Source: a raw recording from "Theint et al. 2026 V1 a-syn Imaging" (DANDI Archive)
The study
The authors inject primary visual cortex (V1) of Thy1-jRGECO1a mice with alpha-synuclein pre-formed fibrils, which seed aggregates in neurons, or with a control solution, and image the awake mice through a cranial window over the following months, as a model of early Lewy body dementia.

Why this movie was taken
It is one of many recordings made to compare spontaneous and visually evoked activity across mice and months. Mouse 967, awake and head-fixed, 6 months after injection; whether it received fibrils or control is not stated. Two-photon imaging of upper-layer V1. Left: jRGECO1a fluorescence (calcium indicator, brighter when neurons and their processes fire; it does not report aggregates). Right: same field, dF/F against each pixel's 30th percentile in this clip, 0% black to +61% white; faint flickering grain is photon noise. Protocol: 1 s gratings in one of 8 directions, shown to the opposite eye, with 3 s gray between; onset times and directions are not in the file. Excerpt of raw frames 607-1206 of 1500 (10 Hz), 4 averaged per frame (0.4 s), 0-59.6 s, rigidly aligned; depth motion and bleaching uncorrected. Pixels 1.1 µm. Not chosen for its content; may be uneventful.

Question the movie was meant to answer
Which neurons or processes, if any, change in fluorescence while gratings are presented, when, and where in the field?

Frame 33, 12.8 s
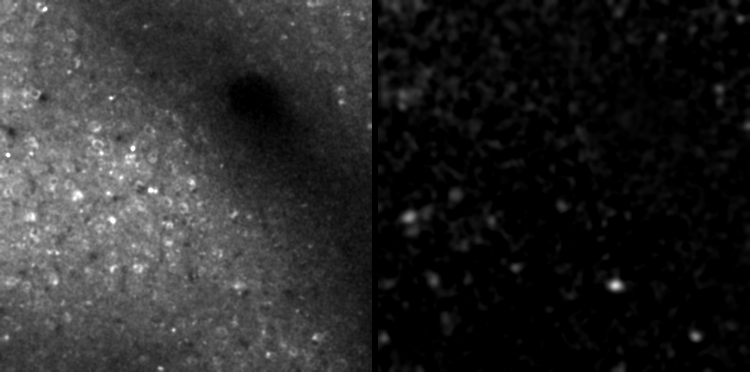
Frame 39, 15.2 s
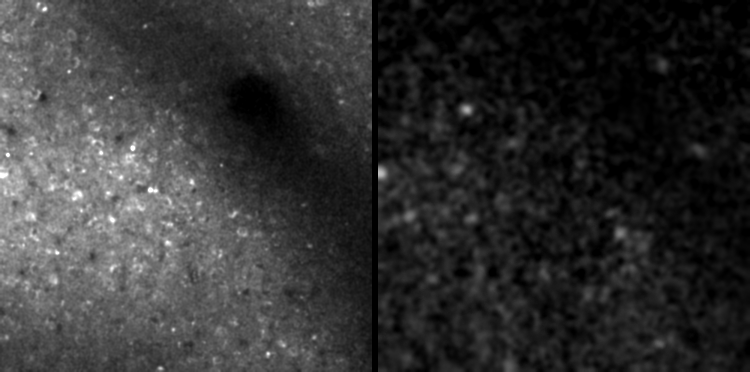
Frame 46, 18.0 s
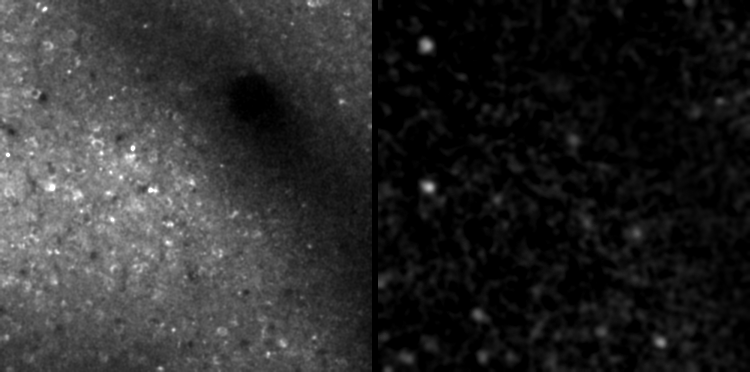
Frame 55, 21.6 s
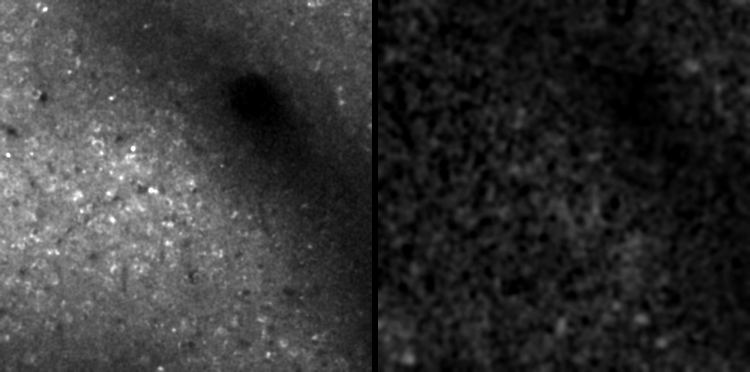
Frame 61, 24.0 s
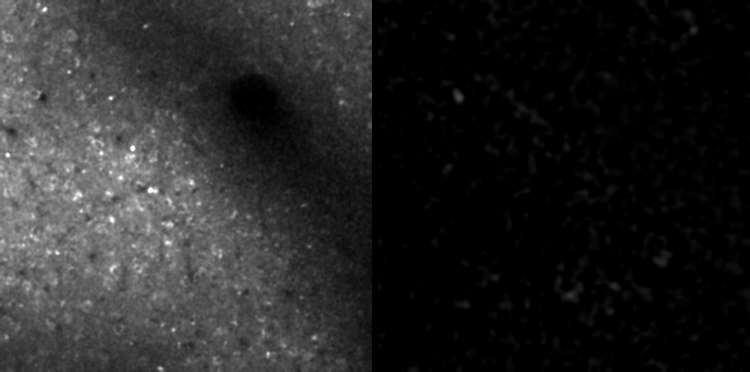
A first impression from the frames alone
A recurring dispersed ensemble reassembles in the broad activations. The same three sites are raised together at 11.6 and 48.4 s, and all appear at some point within the 30-34.8 s activation (two together at 34.0 s). The notes treated these as largely different sets. The 36.8 s separation is not a multiple of 4 s, so stimulus timing alone explains the recurrence poorly. Recurring co-active groups are known in mouse V1; here they may be recruited by internal state or shared recurrent input.

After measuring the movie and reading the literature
Repeating cell trio not distinguished from chance
Two neurons brighten together at 11.6, about 32 and 48.4 seconds and a third clearly joins only some of these bursts; the two key bursts share no more cells than chance predicts, yet the test is too weak to rule out a group of three.

What cannot be tested comes first. The claim needs the remaining raw frames, grating times and directions, and behaviour; none is available. The clip is 60 s of a 150 s recording. Its central test, whether the key episodes share more cells than expected, came out against it.

What is seen: the flashes are real. The ring-shaped cell and the dimmer member of the 44 s pair are the same somata at 11.6 and 48.4 s, and both are active in the 30-34 s burst. The middle cell is doubtful at 11.6 s, where the brighter nearby spot is a different site. At z>3, only 2 of 3 named cells pass in each key episode, and not the same two.

Is it an ensemble? Of 135 active sites, 14 were active at 11.6-12.0 s and 7 at 48.4-48.8 s; one was shared, up to four at looser thresholds. Keeping each cell's event count and the population rate gives 0.6-2.8 by chance, p 0.22-0.68. Removing neighbouring sites that could be one cell, and keeping grating phase, leaves p 0.135-0.225. This meets the first reader's own refutation criterion. But it is a weak test: five to seven shared cells would be needed.

Several measurements point the other way. Nulls that ignore population rate find excess overlap at loose thresholds. Across the 87 well-separated sites, recurring triplets exceed the null by about 1.5- to 1.8-fold, and four of five other movies show recurrence by a related measure, three after correction. The trio itself co-activates three times at the loosest threshold against 0.8 expected (p 0.02), uncorrected for having been picked by eye. So some co-activity in this field goes beyond firing rates; that this trio is part of it is not shown.

Cause is untested. The 36.8 s gap does not exclude the stimulus: neuropil and the ring and dim cells are modulated at 4 s, and 11.6, 32.0 and 48.4 s fall within 0.8 s in that cycle. The middle cell and the event count show no such rhythm. Shared direction tuning, internal state and recurrent input remain inferences.

Could processing have made it? Four-frame averaging widens coincidence to 0.4 s and blurs phase; the 60 s excerpt limits repeats; single-plane imaging leaves depth motion. Dividing by local surround removes whole-field changes, and inverted traces gave no events, so the flashes are not artefacts, but coincidence is coarsely timed.

Recurring V1 ensembles are established (PMC8376248); nothing here is new. The source paper could not be opened.

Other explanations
1) Shared visual drive or tuning, about 25%. For: neuropil is 4-s locked (p 0.006, peak phase 3.69 s); ring and dim cells are 4-s modulated in raw fluorescence (p 0.001, 0.014). For these two cells 11.6, 32.0 and 48.4 s lie at phases 3.6, 0.0 and 0.4 s, within 0.8 s of each other, so a 36.8 s gap with 0.4 s frames does not exclude stimulus timing. Against: onset-only tests p 0.08 (ring) and 0.68 (dim); middle cell not locked (p 0.38; its onsets at 30.4 and 33.6 s are at 2.4 and 1.6 s); population onset count not locked (p 0.99); the triplet excess survives a null keeping each event within one frame of its 4-s phase, though that null cannot keep grating direction.
2) Recurrent or internal-state ensemble, about 12%. For: triplet excess here and recurrence in other movies including the black-screen one. Against: the key episodes' overlap is at chance; no running or pupil data.
3) Artefact of focus, alignment or ROI splitting, about 3%. Cells are discrete rings and no inverted events occur. 37 ROI pairs lay within 16 px and inflated triplet counts; removing them left the excess.

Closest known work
PMC8376248 (opened, passages), nearest: Long-term stability of cortical ensembles, awake mouse V1 layer 2/3. Same: recurring co-active groups in spontaneous and grating-evoked activity, found with circular-shift surrogates and Jaccard similarity. Differs: 5 min sessions, many frames, tracking for weeks. Nothing is left as new here.
PMC8643497 (opened, passages): fibril-seeded mice, awake S1; pair correlations raised during whisking, not when stationary. Other area, no test of repeated membership.
PMC11015011 (abstract only): V1 ensembles under visual stimulation. PMC8853659 (abstract only): arousal and population activity.

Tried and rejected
- My first reading, that nothing beyond chance recurs: withdrawn, because recurring triplets exceed the null.
- My earlier claim that the implant control (2, 3, 4 extra cells give p 0.077, 0.015, 0.004) showed power for a small ensemble: narrowed, as those cells came on top of 2 already shared and a total of 5-7 is needed.
- Circular shifts alone (11.6 s versus 30-34 s overlap p 0.0005): they destroy population bursts; with population rate kept p 0.43.
- Triplet correlation on the selecting frames: circular, repeated without them.
- First ROI centre of the dim cell was 4 px off; recentred.
- Per-cell locking with surround division (33% of ROIs p<=0.01, black-screen 3.8%): partly inherited from locked neuropil, so re-tested raw.

